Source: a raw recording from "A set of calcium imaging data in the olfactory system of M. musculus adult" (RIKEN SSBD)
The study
In vivo two-photon GCaMP imaging of sensory neuron cell bodies, their axon terminals in glomeruli, and mitral/tufted cells, comparing activity during nasal airflow and during odors at several dilutions.

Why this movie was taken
It is one trial of a concentration series that also includes octylamine and blank trials. Olfactory bulb of a living, tracheotomized adult mouse; GCaMP3 (brighter when calcium rises) in mitral/tufted cells, inferred to be dendrites in glomeruli. Odor label 'Pna2700', probably phenethylamine 1:2700. Artificial sniffing, one cycle per 0.6 s (inferred). Stimulus times are not recorded; odor onset near 55 s is inferred from other trials and unconfirmed here. Both panels show the same 509 x 24 µm strip. Top: fluorescence, gray, lightly smoothed. Bottom: dF/F against the mean of 48-53 s, blurred 4 µm: black no change, red +30%, yellow +80%, white +150% or more, blue -25%, cyan -50%. 207 frames, 0.106 s apart, each the mean of 3 scans; an excerpt, 48.0-69.8 s of a 73 s recording. No motion or bleaching correction. The recording was not selected for content and may be uneventful.

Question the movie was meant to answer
Does fluorescence in the strip change around or after the presumed odor time, and if so where, when and in which direction?

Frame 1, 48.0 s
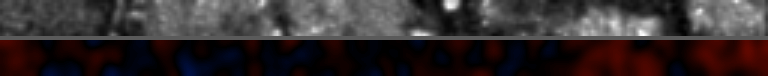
Mitral and tufted cells, the output neurons of the olfactory bulb, each send a primary dendrite into a glomerulus, where its tuft receives glutamate from the axons of sensory neurons sharing one odorant receptor. GCaMP3 in these cells brightens when synaptic drive and spiking let calcium in. The strip probably crosses several glomeruli: broad, finely mottled patches would be tangled dendritic tufts, separated by darker gaps that could be vessels or periglomerular territory, while the small, very bright spots may be individual somata or thick dendrites. Local inhibitory neurons also shape this output, so an odor can raise calcium in some glomeruli and lower it in others. Because the mouse is tracheotomized, the experimenter sets nasal airflow, and airflow alone can drive sensory neurons mechanically. The trial asks what dilute odor, probably phenethylamine, adds to that rhythm.

The network is now in its pre-odor state, with no strongly activated glomerulus. Calcium is only slightly above the baseline mean in the brightest tuft region and the neighboring neuropil at the near end of the strip, and flat or marginally below it elsewhere. That weak, regionally coherent elevation could be one phase of sniff-locked or spontaneous activity, but slight tissue movement or noise could also produce it; one frame cannot tell.

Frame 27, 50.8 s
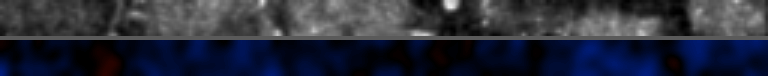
The mitral and tufted dendrites are pulsing around baseline rather than responding to odor: calcium in the brightest tuft and its neighbor at the strip's end swings roughly 5-10% either way, and the current overall dip is one of its troughs.

The timing shows a sniff-locked rhythm rather than random noise. These two tufts rise together at 48.0, 48.5, 49.2, 49.8 and 50.4 s, once in each presumed 0.6 s cycle, and a no-odor trial of the same strip has the same rhythm, so it does not need odor. Regions also differ in phase: the half farther from the end tuft peaks about 0.1-0.2 s later, so at 50.3 s the end tuft is raised while the opposite half is low. Probably each airflow pulse excites sensory neurons mechanically, with glomerulus-specific input and local inhibition setting when each tuft peaks.

Structures hold their lateral position, but small focal shifts from the animal's breathing or heartbeat could still contribute, especially at tissue edges. A true odor response would have to exceed this rhythm.

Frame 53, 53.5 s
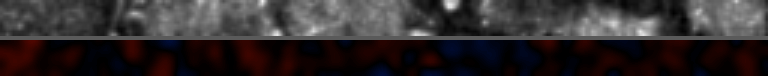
The mitral and tufted dendrites remain in their pre-odor rhythm, and no glomerulus has moved to a new calcium level. Calcium in the brightest tuft is lowest at 50.8, 51.4, 51.9, 52.6 and 53.2 s and rises 4-8% above baseline between these troughs. The 0.5-0.6 s spacing matches one trough per presumed sniff, which supports airflow-locked drive and leaves no need for a slower rhythm.

The regional offset also recurs. At 51.7 s the half of the strip farther from the end tuft is raised while that tuft is nearly flat. At 52.1 s, as at 50.3 s, the end tuft is raised and the opposite end is low. The end tuft and its bright neighbor therefore peak roughly 0.15 s earlier in each sniff, perhaps through faster sensory input or different periglomerular inhibition. Tissue pulsation tilting the focal plane could mimic this. These swings set the background any odor response must exceed.

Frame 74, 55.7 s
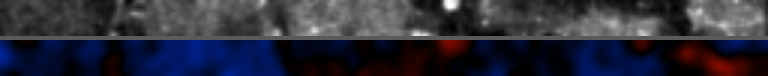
The mitral and tufted dendrites keep their rhythm at first, then glomeruli begin to diverge just after the presumed odor onset. The brightest tuft and its neighbor at the strip's end rise together at 53.9 and 54.6 s, dip between, are low at 55.0 s and rise again at 55.2-55.3 s, so sniff-locked drive still reaches them once per cycle. Calcium is widely low again by 55.5 s.

At 55.7 s the two neighbors part: a band within the end tuft rises by about 15%, while the brightest tuft fails to make its expected rise and stays about 7% low, and a glomerulus toward the opposite end falls to about 10% low, slightly deeper than before. A compact bright structure, possibly a soma, also rises. This could be early odor excitation in some mitral/tufted cells, with periglomerular inhibition or lost sensory drive in others. The same band-and-dip pattern appears around this time in a trial with the stronger dose of this odor and not in the no-odor trial, which favors odor. A focal shift could mimic part of it, but the neighboring tissue keeps its position.

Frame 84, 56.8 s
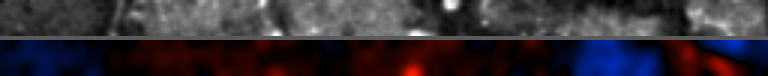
Two neighboring tufts now behave differently from the baseline rhythm, as a sustained odor effect near the presumed onset would predict. The tuft beside the end tuft stays below baseline throughout, swinging between about 7% and 16% low, so sniff-timed input still reaches its mitral/tufted dendrites but rides on a lowered level. Reduced sensory drive or lateral inhibition from periglomerular and short-axon cells could hold it down.

The glomerulus toward the opposite end is low at 55.7 and 56.2 s, about one presumed sniff apart, then rises to about 12% above baseline at 56.5-56.6 s and is fading by 56.8 s. Its deep fall was therefore probably rhythmic, not lasting suppression.

A compact structure at the strip's edge, perhaps a soma or thick dendrite, begins to rise at about 55.8 s and reaches a third to a half above baseline, whereas the possible soma noted at 55.7 s fades toward baseline. The end tuft's raised band persists beside a decrease. Because the stronger dose of this odor produces nearly the same map and the no-odor trial does not, excitation of some dendrites and inhibition of others is more likely than a focal shift.

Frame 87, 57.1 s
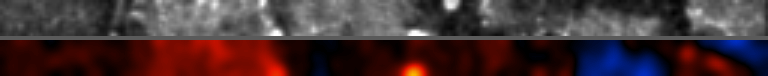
One glomerulus toward the far end from the end tuft is now clearly recruited. Its mitral/tufted dendrites are near baseline at 56.9 s, then calcium climbs to about 15-20% above baseline by 57.1 s, across the tuft and up to its border, while the adjoining glomerulus stays almost flat. Such a sharp boundary fits sensory axons of one receptor type releasing glutamate onto their own tuft, and a rise with no paired decrease argues against a focal shift.

The rise comes about one presumed sniff after the 56.5-56.6 s peak, so the input is airflow-timed. It need not be odor: in a no-odor trial the same glomerulus begins similar pulses at about 56 s, and stronger ones, near 40%. Carrier air, a valve-linked change in flow or a trace of solvent could drive it. The outermost glomerulus only moves from below to slightly above baseline, within its rhythm.

The compact structure at the strip's edge climbs further, to about 70% at its center, possibly as a juxtaglomerular tufted cell fires; it stays flat in the no-odor trial, so it is the better candidate for odor excitation. The tuft beside the end tuft stays low, and the end tuft's paired bands persist.

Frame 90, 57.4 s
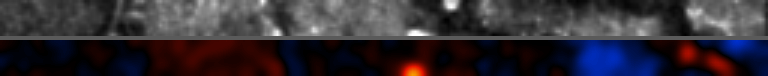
The recruited glomerulus is now losing its calcium transient, as expected if its mitral/tufted dendrites are driven in brief, airflow-timed bursts. Calcium is still about 17% above baseline at 57.2 s, then falls across the whole tuft at 57.3 s to about 6% by 57.4 s. The outermost glomerulus also slips from slightly above to around baseline, so the fall is partly shared, but only the recruited tuft remains clearly raised. Between pulses, sensory glutamate release probably stops and periglomerular inhibition may help end firing.

A fall of two thirds in 0.2 s is near the limit for GCaMP3, whose decay was about 220 ms in beating heart cells (PMC4630588), so indicator kinetics alone do not require a focal-plane movement, although pulsation may sharpen the fall. A similar rise on the next sniff would favor repeated sensory drive.

The compact structure dips to its trough at 57.3 s, about 45% at its center, and is already rising again at 57.4 s, so it runs ahead of the recruited tuft. The low tuft and the end tuft's paired bands persist, so they outlast the rhythm.

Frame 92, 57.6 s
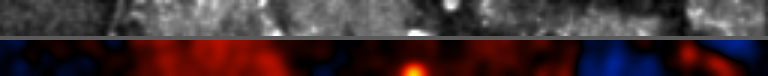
The recruited glomerulus is driven again, on the next presumed sniff. Calcium in its mitral/tufted dendrites starts up from about 7% above baseline at 57.5 s and reaches about 16% by 57.6 s, about half a second after the 57.1 s rise. The tuft fills to its border while both flanking glomeruli stay near baseline, so a fresh pulse of glutamate from its own sensory axons is more likely than a strip-wide focal shift. Repetition supports airflow-timed drive rather than odor specifically, because this glomerulus also pulses in the no-odor trial.

The compact structure climbs back to about 75% at its center, and neuropil between it and the low tuft rises weakly, probably on the same pulse. The low tuft also recovers partly, from about 16% to 10% below baseline, so it still follows the sniff on a lowered level, as tonic inhibition or weaker input would allow. The end tuft's paired bands remain.

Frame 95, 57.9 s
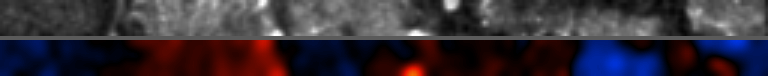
The recruited glomerulus completes another calcium pulse, so its mitral/tufted dendrites keep following the presumed sniff. Calcium peaks at about 20% above baseline at 57.7 s, roughly 0.6 s after the previous peak, then falls to about 8% in the tuft's interior by 57.9 s. Sensory glutamate release probably comes in airflow-timed bursts, strongest in this glomerulus, whose flanking neighbors do not share the peak.

The decline is shared, however: both neighbors slip just below baseline, the compact structure drops from about 70% to half, and the low tuft deepens again to about 16% low. A common pause in airflow drive or an inhibitory phase would do this, and pulsation may add to it. The recruited tuft's inner border stays near 16% as its interior fades, perhaps through longer-lasting dendritic calcium or slight displacement of that edge. The end tuft's raised band shrinks into patches while its decrease spreads, so this pattern also swings with the sniff.

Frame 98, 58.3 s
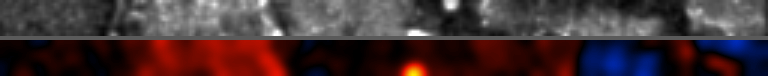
The recruited glomerulus is driven yet again, still paced by airflow. Calcium in its mitral/tufted dendrites falls almost to baseline by 58.1 s, is still low at 58.2 s, then jumps to about 17% above baseline at 58.3 s, again about 0.6 s after the last rise. Its raised inner border has mostly faded by 58.1 s, so it only lagged the interior. The near-complete reset suggests that each burst of sensory input ends before the next. The repeats do not by themselves show odor excitation, since airflow without odor also makes this glomerulus pulse.

The compact structure leads: it is already about 80% above baseline at 58.2 s, while the tuft is still low, and this exceeds its earlier highs of 70-75%. If it is a tufted cell, earlier or stronger input and calcium left over from previous sniffs could explain this. The outermost glomerulus returns to about baseline and the neuropil beside the low tuft rises weakly, as if sharing the pulse. The low tuft stays below baseline, and the end tuft's paired bands persist.

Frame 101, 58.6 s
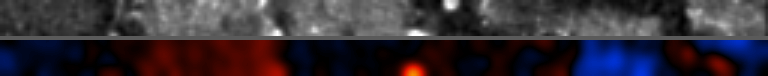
The recruited glomerulus completes another calcium pulse, about as large as the last. Calcium in its mitral/tufted dendrites peaks at about 20% above baseline at 58.4 s, roughly 0.6 s after the last peak, then falls to about 8% by 58.6 s. Peaks of about 18-20% at 57.2, 57.7 and 58.4 s, with no build-up or decline among them, suggest that each sniff drives its sensory axons about equally, with no clear adaptation yet.

The compact structure peaks earlier, at 58.2-58.3 s, and is already falling toward 65% while the tuft is still rising. If it is a tufted cell, it may belong to another glomerulus with faster input.

The tuft's inner border again outlasts its interior, as at 57.9 s. Slower calcium clearance in a thicker dendrite there could explain this, but so could edge displacement. The outermost glomerulus and middle neuropil slip back toward baseline and the low tuft deepens slightly, so the falling phase remains shared, through a pause in airflow drive, inhibition or pulsation.

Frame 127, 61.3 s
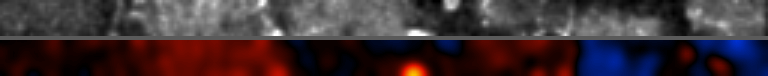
The recruited glomerulus stays engaged, and its mitral/tufted dendrites keep swinging rather than building to a plateau. Calcium peaks at about 15% above baseline at 58.9, 59.5 and 60.1 s, 12% at 60.7 s and 13% at 61.3 s, and falls to 1-5% between. One peak per 0.6 s fits airflow-timed sensory input. The peaks are about a third smaller than the 20% reached at 58.4 s, so adaptation or growing inhibition probably weakens the drive. The no-odor trial shows a similar decline, so odor need not cause it.

At 60.0 s the compact structure, near 75-80% at its center, and the neuropil toward the low tuft are raised while the recruited tuft is low; the compact structure also falls before the tuft at the end of each pulse. This supports its earlier phase, by about 0.1 s, perhaps through faster input. The tuft's inner border resets by 60.4 s, which argues against lasting edge displacement.

The low tuft stays about 7-16% below baseline while still following the sniff, and the end tuft's paired bands persist. The stronger dose of this odor gives the same tuft a similar lasting fall and the no-odor trial does not, which makes odor-linked inhibition more likely than displacement.

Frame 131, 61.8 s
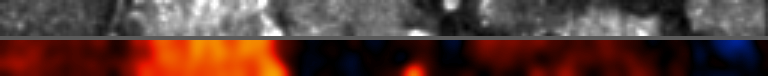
The recruited glomerulus suddenly responds more than twice as strongly as before, the largest excitation so far. Calcium in its mitral/tufted dendrites falls from about 13% above baseline to 6% by 61.5 s, then climbs to about 20% at 61.7 s and 45% at 61.8 s, against earlier peaks near 20%. The whole tuft brightens, with a sharp edge against its still-flat inner neighbor, so its own sensory axons probably deliver a much larger glutamate burst, timed by the sniff.

The burst comes about 6 s after glomeruli first diverged, and other effects reverse with it: the low tuft climbs from about 11% below baseline to 8% above, and the end tuft's raised band has disappeared. The compact structure has decayed to about half above baseline and no longer leads. Together this looks more like the end of an odor pulse than its arrival, with cells rebounding as suppression lifts, although the valve time is unrecorded. In other work some odor-inhibited juxtaglomerular neurons resume firing at odor end above their starting rate (PMC3578271). Similar bursts occur at about 61.3 s with the stronger dose of this odor and with dilute octylamine, but not in the no-odor trial. The outermost glomerulus also rises, to about 12%.

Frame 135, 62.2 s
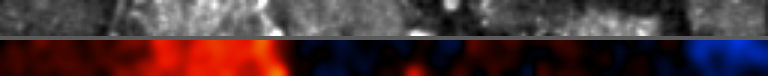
The recruited glomerulus completes its strong pulse: calcium in its mitral/tufted dendrites peaks at roughly 55% above baseline at 61.9-62.0 s, with parts above 60%, then falls to about 30% by 62.2 s. Even partly decayed, it exceeds the earlier peaks. The inner border falls slightly later than the interior, while the inner neighbor stays flat, which fits a large glutamate burst from this tuft's own sensory axons. The outermost glomerulus peaks with it at about 18% and fades, so it probably shares some of the drive, whereas the compact structure declines from half to about a quarter, supporting separate input that has now ended.

At the opposite end, the last glomerulus sinks to about 10% below baseline, deeper in part of the tuft, and the bright tuft beside it dips slightly below baseline at 62.1 s, as its sniff rhythm would predict, without returning to its earlier low level. The end tuft's paired bands are gone. Its mitral/tufted dendrites may be passing from mixed excitation and inhibition into inhibition or lost drive; the neighboring tissue holds its position.

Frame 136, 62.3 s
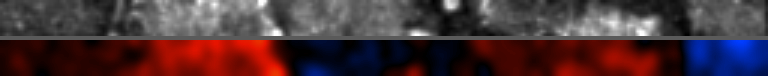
The tuft beside the end tuft is now driven above baseline again, on the next sniff. Calcium in its mitral/tufted dendrites goes from near baseline at 62.2 s to roughly 15-20% above it, and the neuropil toward the middle rises too. This comes about half a second after its previous rise at 61.8 s. Its internal texture brightens in place with little sideways movement, so a new glutamate pulse is probable. Twice as high as on the previous sniff and above its pre-odor peaks, this tuft is no longer suppressed and may be rebounding as odor-linked inhibition lifts. The tuft also overshoots after the stronger dose of this odor, while it never falls or overshoots in the no-odor trial.

The recruited glomerulus is still clearing calcium, down to about 20%, and its lagging inner border has nearly caught up. The bright tuft may therefore receive this pulse slightly earlier, as it did before odor. The compact structure keeps declining. The end tuft stays about 14% below baseline, so the drive is not shared along the strip; lateral inhibition or weaker sensory input could keep it low.

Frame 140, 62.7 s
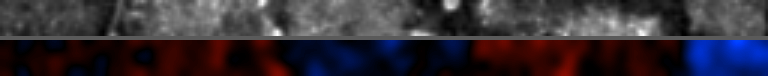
The recruited glomerulus does not repeat its strong burst. Calcium in its mitral/tufted dendrites pauses at just under 20% above baseline at 62.4-62.5 s, when the next sniff should peak, then falls to about 6% by 62.7 s. The pause probably marks a weak input riding on the decay. A single large burst followed by a weak one fits a brief rebound as odor ends, cut short by receptor adaptation or presynaptic inhibition. The same burst, pause and decay follow the stronger dose of this odor, so an isolated tissue movement is unlikely.

The bright tuft beside the end tuft and the middle neuropil instead complete a clear pulse, with the tuft near 22% at 62.4 s and close to baseline by 62.7 s. The outermost glomerulus rises to about 9% with them, so the sniff drive is still shared, but its weighting has shifted between glomeruli. The compact structure is back near baseline, so its excitation has ended. The end tuft stays about 15% low throughout this pulse, as sustained inhibition or lost drive would predict.

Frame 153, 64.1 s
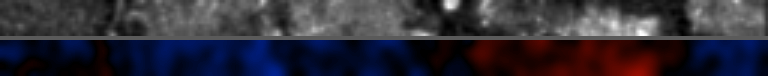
The recruited glomerulus has dropped out of the response. Calcium in its mitral/tufted dendrites falls from a weak rise at 62.7 s to baseline at 62.9 s and about 7% below by 63.5 s, recovers to near baseline at 63.7 s, then sinks again. The raised sniff pulses seen until 61.3 s therefore do not last, though a small sniff swing continues. Sensory adaptation, periglomerular inhibition or the end of the stimulus could each silence it; the no-odor trial shows a similar fall to below baseline, so bleaching or slow drift may account for much of the lower level.

The bright tuft beside the end tuft is still driven, reaching about 22% at 62.9 s, 16% at 63.6 s and 11% at 64.1 s, with falls to about baseline between. Pulses near 0.6 s and shrinking peaks fit airflow-timed input with a fading rebound. The outermost glomerulus peaks about 0.1 s later, near 9% at 63.0 s, and weakly again at 63.7 s, as slower input would predict. The end tuft stays 9-16% low until 64.0 s, then recovers to about 6% low at 64.1 s.

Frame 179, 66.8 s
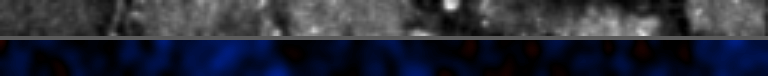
The mitral/tufted network settles back into its pre-odor airflow rhythm, with no glomerulus held at a raised level. The bright tuft dips slightly below baseline at 64.5, 65.1, 65.7, 66.2 and 66.8 s and rises to about 10% between, at 64.7, 65.4, 66.0 and 66.5 s. The spacing is one pulse per presumed 0.6 s sniff and the size matches the swings before odor, so its extra drive has ended while ordinary airflow input continues.

The end tuft falls to about 11% low at 64.5 s, then recovers to around baseline from 64.7 s and swings in step with the bright tuft, reaching slightly above baseline at 65.4 and 66.0 s. It is therefore no longer held down by inhibition or lost drive.

The outermost glomerulus makes only weak rises, and these still follow the bright tuft's peaks by about 0.1 s.

The recruited glomerulus stays about 3-9% low, with a small sniff swing. The no-odor trial ends at the same lowered level, so bleaching or slow drift explains this better than lingering odor-evoked inhibition.

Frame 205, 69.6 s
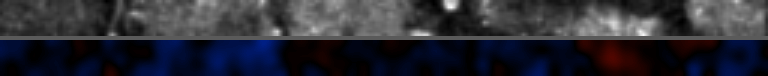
The mitral/tufted network continues its weak, rhythmic activity, with no renewed odor-like response. Calcium in the bright tuft rises to about 11% above baseline at 67.2 s and 4-7% at 67.8, 68.3, 69.0 and 69.5 s, with lows of 6-9% below at 67.5, 68.1, 68.7 and 69.3 s. One rise per 0.6 s shows that airflow probably still drives its sensory axons. The end tuft joins each rise but gradually reaches less high and ends just below baseline, so shared input is weighted unequally or a slow loss of signal lowers it.

The recruited glomerulus stays about 1-9% low with the same small rhythm. It reaches the same low level in the no-odor trial, so uncorrected bleaching or drift is the likelier reason than lasting inhibition.

Its strong excitation was thus transient and was followed by a brief overshoot in the bright tuft. Comparison with the no-odor trial separates these: the glomerulus's modest pulses occur without odor, whereas its single large late burst and the bright tuft's fall and overshoot do not.

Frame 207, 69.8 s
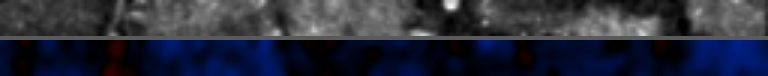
The mitral/tufted network ends the excerpt in the falling phase of its weak rhythm. Calcium in the bright tuft drops from about 4% above baseline at 69.6 s to near baseline at 69.7 s and about 4% below by 69.8 s, while the end tuft sinks from about 3% to 10% low. The bright tuft was also low at 69.3 s, so its lows lie about 0.5-0.6 s apart, as airflow-timed glutamate release with pauses between sniffs would produce. The drop is small and ordinary for this rhythm, although tissue pulsation or noise may add to it.

The recruited glomerulus stays about 6% low, and its inner neighbor is near baseline. By now most of the strip is slightly below baseline, as it also is late in the no-odor trial, which points to bleaching or slow drift more than lasting inhibition. No glomerulus remains excited, so the strong burst near 61.8 s left no lasting increase here.

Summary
Mitral and tufted dendrites receive glutamate from sensory axons in glomeruli, while local inhibition shapes their output. Artificial airflow can probably drive these axons mechanically, and odor adds glomerulus-specific input.

From 48 to 55 s, calcium pulsed about 5-10% around baseline once per 0.6 s, as it does in a no-odor trial. From 55.7 s the glomeruli diverged: the bright tuft near the strip's end fell and stayed 7-16% below baseline while still following the sniff, a band in the end tuft rose, and from 55.8 s a compact structure, possibly a soma, climbed to 50-80%. From 56.5 s, one glomerulus toward the opposite end pulsed to 12-20% once per sniff, with shrinking peaks after 58.4 s, then rose once to about 55% at 61.9-62.0 s. By 62.9 s it was at baseline, and it later stayed a few percent low. The bright tuft overshot, reaching about 22% at 62.4 and 62.9 s, and was back to its pre-odor rhythm by about 64.7 s. By 69.8 s most of the strip was slightly below baseline, as in the no-odor trial, probably through bleaching or drift.

The bright tuft's loss, the end tuft's paired bands and the compact structure's rise recur in nearly the same pattern with the stronger dose of this odor, are absent without odor, and come with little displacement of surrounding tissue. A focal shift is therefore an unlikely main cause.

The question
Yes, fluorescence changes after the presumed odor time, in both directions and differently between glomeruli. From 55.7 to about 61.5 s the bright tuft falls (mean about 13% low), while the compact structure and a band of the end tuft rise. These are the best odor candidates. At about 61.7-62.0 s the recruited glomerulus bursts and the bright tuft rebounds, while the end tuft falls to about 15% low until 64 s. About 6 s after the first changes, this looks like an effect of odor ending, and it also follows the stronger dose.

The recruited glomerulus's modest pulses from 56.5 s are not evidence of odor: it pulses more strongly, to about 40%, in the no-odor trial. Stimulus times are unrecorded and only one no-odor trial was compared, so the odor attribution is probable, not proven.

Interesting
1. The recruited glomerulus pulses less with odor present than without it, then bursts when odor probably ends. Odor may suppress its response to carrier air, with a rebound afterward; a similar late burst follows dilute octylamine but not the no-odor trial. I am fairly sure of the sequence, unsure of the cause. Repeated trials with recorded odor and airflow, alongside imaging of sensory terminals, would test it.

2. Glomeruli peak at different sniff phases: the end and bright tufts lead the recruited and outermost glomeruli by about 0.1-0.15 s. The order recurs in the no-odor trial, so my confidence in it is good. Input speed or inhibition could set it, and pulsation could contribute. Faster imaging with a calcium-insensitive reference, with airflow paused or its rate changed, would test this.

3. The bright tuft falls during odor and overshoots afterward, as it also does with the stronger dose and with octylamine 1:100, but not in the no-odor trial. Some odor-inhibited juxtaglomerular neurons rebound this way in other work (PMC3578271). Lateral inhibition or suppressed sensory input could cause the fall, and the movie cannot tell which. My confidence in a neural response is moderate to good. Imaging its sensory terminals, then locally blocking inhibition, would separate these.

